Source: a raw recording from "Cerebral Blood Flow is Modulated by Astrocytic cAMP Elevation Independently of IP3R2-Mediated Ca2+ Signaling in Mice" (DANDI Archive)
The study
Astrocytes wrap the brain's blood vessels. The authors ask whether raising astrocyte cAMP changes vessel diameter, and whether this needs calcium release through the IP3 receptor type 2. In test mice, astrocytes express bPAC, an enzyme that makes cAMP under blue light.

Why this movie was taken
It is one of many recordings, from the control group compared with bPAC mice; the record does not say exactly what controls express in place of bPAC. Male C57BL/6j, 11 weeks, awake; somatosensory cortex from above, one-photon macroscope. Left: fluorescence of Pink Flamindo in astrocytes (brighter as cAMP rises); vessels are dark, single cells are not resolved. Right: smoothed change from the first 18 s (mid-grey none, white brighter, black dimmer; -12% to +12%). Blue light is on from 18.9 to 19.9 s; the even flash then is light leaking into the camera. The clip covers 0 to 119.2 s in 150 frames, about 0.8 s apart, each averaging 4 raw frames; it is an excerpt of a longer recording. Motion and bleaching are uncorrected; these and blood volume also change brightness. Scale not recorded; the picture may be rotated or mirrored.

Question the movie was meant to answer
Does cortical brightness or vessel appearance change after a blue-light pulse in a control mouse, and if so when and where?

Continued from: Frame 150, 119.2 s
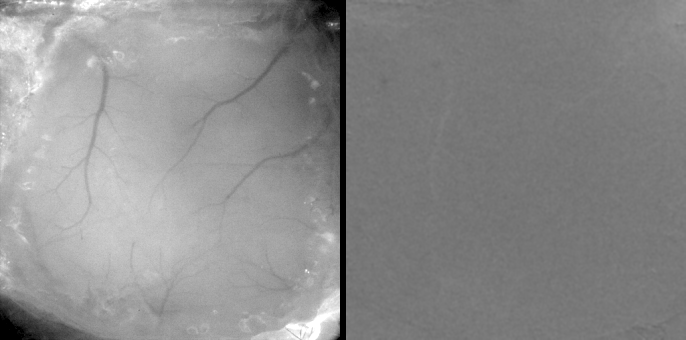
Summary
Astrocytes sheathe cortical vessels with their endfeet, and their cAMP depends on the balance of adenylyl cyclase and phosphodiesterase. Pink Flamindo reports that balance, but haemoglobin absorption and brain movement also alter its brightness. Before the pulse the cortex rested near baseline, with brief lifts of up to 0.7% (2.4 and 5.6 s) and trunk brightening at 18.4 s. The flash at 19.2 s was leaked light; its tail persisted at 20.0 s, and a central trace of about 0.7% at 20.8 s had gone by 21.6 s. Through 36.0 s the parenchyma stayed within about 0.4% of baseline. Vessel-led brightening followed at 37.6–39.2 s and, most widely, at 47.2 s, when three trunks brightened. The tissue peaked about 1.8% up near 50 s and stayed slightly bright until about 65 s. Another lift of about 1.9% came at 76–78 s. The trunks darkened and brightened in turn (for example 73.6, 80.0, 92.8, 96.8, 111.2 and 115.2 s), probably through small changes in blood content, with focus shifts and tilt contributing. From about 86 s the tissue swung around a level about 1% lower, as slow bleaching would produce, and it was 0.8% down at 119.2 s.

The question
The movie answers this partly. Beyond the flash and its sub-second trace, no sustained light-locked change in cortical brightness or vessel appearance follows the pulse. A bPAC mouse of the same study, given the same pulse, was about 15% brighter within 2 s and took roughly 80 s to return, so a response of that kind is clearly absent here. Transient changes do occur, along the trunks and across the parenchyma, largest at about 47–51 and 76–79 s. They begin long after the light and start with vessel and edge changes; another awake run of this mouse, and one of another control mouse, also drift and swing by 1–2%, so they look spontaneous. The long trunk's proximal half looked 3–6% narrower at 48–51 and 77–82 s, but mostly by one edge and during tilt or refocus, so constriction is not established. The late 1% dimming resembles the slow decline in other controls. One pulse in one animal cannot exclude a small delayed effect, and slow cAMP changes offset by bleaching could be missed.

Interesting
Separate trunks changed together at 47.2, 92.8, 96.8, 111.2 and 115.2 s, and in quick swings the trunks were level with the tissue or slightly ahead of it. This could reflect arousal or a systemic circulatory swing acting on many vessels. The same mouse under ketamine-xylazine was much steadier before its pulse (0.1% against 0.3% scatter), which fits an awake-state cause but not which one: movement and arousal both stop. I am fairly sure of the shared timing but unsure of the cause. Pupil, movement and pulse recordings, with haemoglobin reflectance imaging, would help.

The long trunk fluctuated most, while the fine lower vessels seldom joined. It may be an artery, since vasomotion is strongest along arterial walls (PMC12361817), but its size or focal depth could also explain this. Confidence is low. Oxygenation imaging could identify arteries, and two-photon line scans could measure diameter.

After 47.2 s the tissue stayed bright for nearly 20 s, well beyond the main vessel traces. An arousal-driven astrocyte cAMP rise is possible, but in mouse cortex it took more than 10 s of noradrenergic drive to raise Pink Flamindo, and a 10 s air puff did not (PMC6981284). The brightest change lay along the upper margin, so brain tilt or slow refilling is more likely. Confidence is low. A cAMP-insensitive Pink Flamindo mutant, haemodynamic and motion correction, and beta-adrenergic blockade would separate them.

